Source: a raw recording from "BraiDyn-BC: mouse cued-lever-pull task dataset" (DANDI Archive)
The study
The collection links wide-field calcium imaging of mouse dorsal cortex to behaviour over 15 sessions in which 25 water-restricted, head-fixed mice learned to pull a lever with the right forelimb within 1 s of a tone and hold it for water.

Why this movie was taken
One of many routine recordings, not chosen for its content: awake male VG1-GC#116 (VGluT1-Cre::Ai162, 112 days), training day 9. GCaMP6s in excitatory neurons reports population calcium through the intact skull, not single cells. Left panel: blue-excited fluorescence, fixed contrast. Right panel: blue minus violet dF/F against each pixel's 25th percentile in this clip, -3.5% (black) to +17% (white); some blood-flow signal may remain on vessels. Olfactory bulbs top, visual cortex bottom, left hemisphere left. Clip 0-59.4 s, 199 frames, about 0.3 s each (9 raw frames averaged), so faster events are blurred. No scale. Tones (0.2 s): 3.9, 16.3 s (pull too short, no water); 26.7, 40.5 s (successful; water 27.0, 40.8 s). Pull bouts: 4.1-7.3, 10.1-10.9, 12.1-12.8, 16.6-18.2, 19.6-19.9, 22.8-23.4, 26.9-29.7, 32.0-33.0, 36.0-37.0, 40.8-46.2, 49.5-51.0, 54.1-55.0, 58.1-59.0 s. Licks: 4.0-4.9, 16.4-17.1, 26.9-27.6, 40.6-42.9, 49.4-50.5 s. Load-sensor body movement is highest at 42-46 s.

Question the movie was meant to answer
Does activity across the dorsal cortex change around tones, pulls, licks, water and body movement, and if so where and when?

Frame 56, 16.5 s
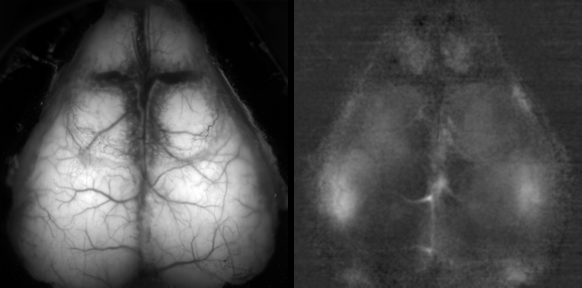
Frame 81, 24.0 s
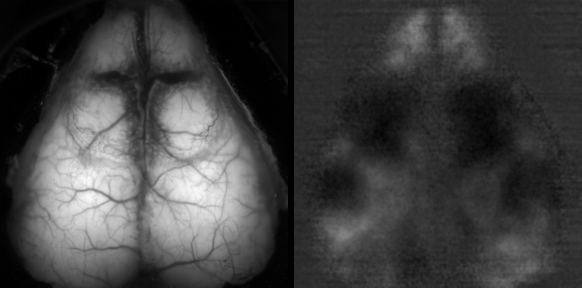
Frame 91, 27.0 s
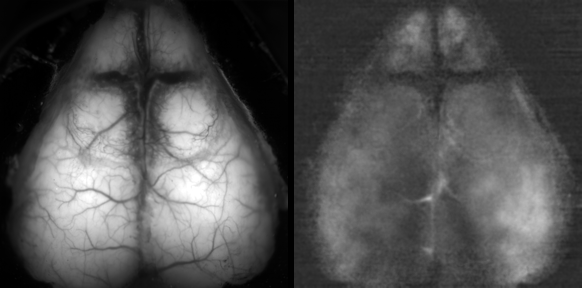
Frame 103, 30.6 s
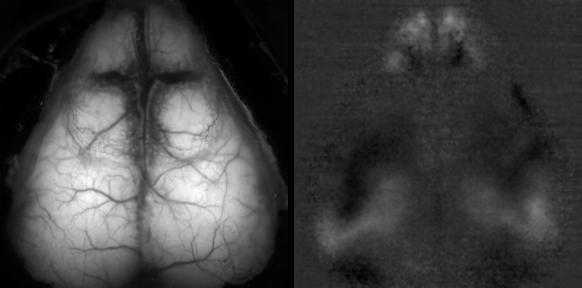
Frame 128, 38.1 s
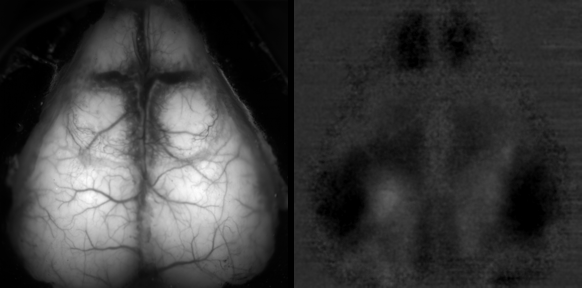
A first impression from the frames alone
A compact lateral focus re-activates inside a still-suppressed surround, together with a frontal-motor pair, while the mouse is quiet. The refilling lateral trough does not lighten evenly: a small active centre appears within or beside tissue still below reference (left at 15.0 and 35.4 s, right at 25.2 s). Paired frontal-motor foci are raised in the same frames and faintly again at 39.0 and 48.3 s. The notes report a nearly silent load sensor in several of these intervals. Established knowledge: whisker somatosensory and whisker motor cortex are strongly connected and active together during whisking. Inference: this may be whisking that resumes after movement stops, or a spontaneous sensorimotor pattern with surround suppression. The side that leads varies, which a fixed rebound would not predict.

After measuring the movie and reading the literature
Whisker-area foci brighten in quiet gaps between pulls
In five of seven pauses of at least three seconds between one mouse's lever pulls, a small patch in the side cortex (probably whisker-sensing) and a matching pair of frontal patches brightened while much of the neighbouring body cortex was near its lowest level, but whether the whiskers were moving cannot be seen.

Untested first: no whisker video, atlas or 30 Hz data were available, so whisking, area identity and cause are inference.

In the pauses between pulls this mouse's cortex does not simply go dark. Much of the limb and anterolateral territory sinks to low levels, and a compact lateral patch brightens with two symmetrical frontal patches. The first reader's description holds. At 15 s the left patch goes from +4.2 to +9.6% in under a second; at 25 s the right patch leads; at 35 and 39 s the left does, though at 39 s the surround is only near zero. Blue signal alone shows the foci, so that proposed refutation fails.

Events occur in 5 of 7 between-pull gaps of at least 3 s, in 0 of 5 shorter ones and in no pull (with the listed pull times). Five of the seven stillest load bins contain one, but one early event and the ends of two others fall in bins with movement. The task imposes 3-4 s gaps, so "after movement" and "before the next pull" cannot be separated. As a template the pattern is no more recurrent than many others.

A similar pattern is visible in 3 of 5 other clips, but strict events outside pulls occur in only 2 of 5. Lateral and frontal contrast correlate in 4 of 5, not in the rest clip (r 0.07), and two of those clips had a poorly placed right frontal region. Seed maps from the lateral patch return its opposite counterpart; the frontal partner is strong on both sides in only 2 of 6. I infer barrel and whisker-motor cortex; the source maps right-whisker responses to left barrel cortex.

Surround suppression is not shown. Zero is each pixel's own 25th percentile in this excerpt, which can make a quiescent surround look suppressed; anterolateral cortex rises with the focus in 4 of 4 events, and limb signal falls in 2 of 4. Frame averaging blurs timing but would not create the foci.

The frontal patches rose first in 9 of 10 comparisons here, as motor cortex excitation before whisking would predict (PMC5196025). But no other significantly correlated clip shows that lead, and the olfactory bulb is low in four events, giving no support to active sniffing. A spontaneous quiet pattern stays open (PMC8253780).

The source text I read does not report this; Fig. 7 may plot related traces. The nearest paper, PMC9671502, already describes slow pre-pull activity in quieting mice; what remains is the spatial form. I judge it real, partly repeated and expected. Face video at these times would settle whisking against rest.

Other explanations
(1) Spontaneous quiet-wakefulness pattern without whisking, about 0.25 (included above). For: load mostly low, bulb low in four events. Against: the rest clip shows the pair least by contrast. (2) Anticipation of the next tone or pull, about 0.15. For: all six main-movie events end within 1.8 s of the next pull. Not separable: the task imposes 3-4 s pull-free gaps, so time since the last pull and time to the next are confounded. Against: frontal pair is bilateral though the right forelimb pulls. (3) Uneven recovery or indicator decay after movement, about 0.1. Against: focus and frontal pair rise to +3 to +9.6%, which decay cannot produce. (4) Blood-flow or display artefact, under 0.05 for the foci; but the negative surround is exaggerated by the percentile reference and violet subtraction, and clipped at -3.5%. (5) Lateral inhibition by the focus, about 0.05: limb signal falls in 2 of 4 events, is flat in 1 and rises in 1; anterolateral rises in 4 of 4.

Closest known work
Nearest: PMC9671502 (opened, passages): mice self-initiate lever pulls under widefield imaging; slow pre-pull changes seconds ahead, decreasing body movement, barrel, limb and motor areas analysed, oscillation attributed to repeated pulls. Same: widefield, lever, quiet pre-pull gap, several-second rhythm. Differs: area signals and decoding; no barrel focus with frontal pair in the passages read. Left as new: only the spatial form in these cued-task gaps. PMC5196025 (opened, one passage): wM1 receives strong wS1 input, its L5 neurons are excited before spontaneous whisking, wS1 contributes to whisking initiation; electrophysiology with tracked whisking. PMC8253780 (opened, passages): barrel cortices coupled across hemispheres in quiet wakefulness, less in whisking; electrophysiology. PMC10120783 (opened, passages): after spontaneous locomotion M2 activation stays raised; after motorised stopping, activity falls below rest. PMC8285666 (opened, passages): whisker-evoked wS1/wM1/wM2 activation; sensory-evoked. PMC5174115 (opened): review; returned passages did not describe this pattern. PMC13738511 (opened, abstract only): rotational rest dynamics predict cue-evoked lever pulls; may concern similar data, not checkable.

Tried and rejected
Subtraction artefact: foci remain in blue only. Clipping: 0.34% of right-panel pixels, truncates the deepest surround. Averaging and excerpting: nine raw frames per 0.3 s frame blur and limit the frontal lead but cannot make a compact focus; the 25th-percentile reference is clip-dependent and can make the quiescent surround look suppressed; one minute of a 30-minute session cannot give a rate. Active surround suppression: not supported. Template uniqueness: within the range of other templates. General frontal lead: rejected (zero lag in three task clips, frontal later in one). Frontal contrast vs load does not generalise: rho -0.77 main, -0.51, -0.75, -0.54 in three mice, but 0.04 in the same mouse day 14 and +0.46 at rest. Lateral contrast vs load: not significant in 16130958 (p 0.075) and rest (p 0.42). Strict detector in other movies: 2, 4, 1, 0, 0 frames; other-mouse ROIs were not registered. Leading side by pulling limb: left in 4, right in 1, mixed in 1, too few to test. Tests needed but not possible here: whisker video on both sides, atlas registration, 30 Hz raw frames, whole-session averages, trials separating time since pull from time to cue.

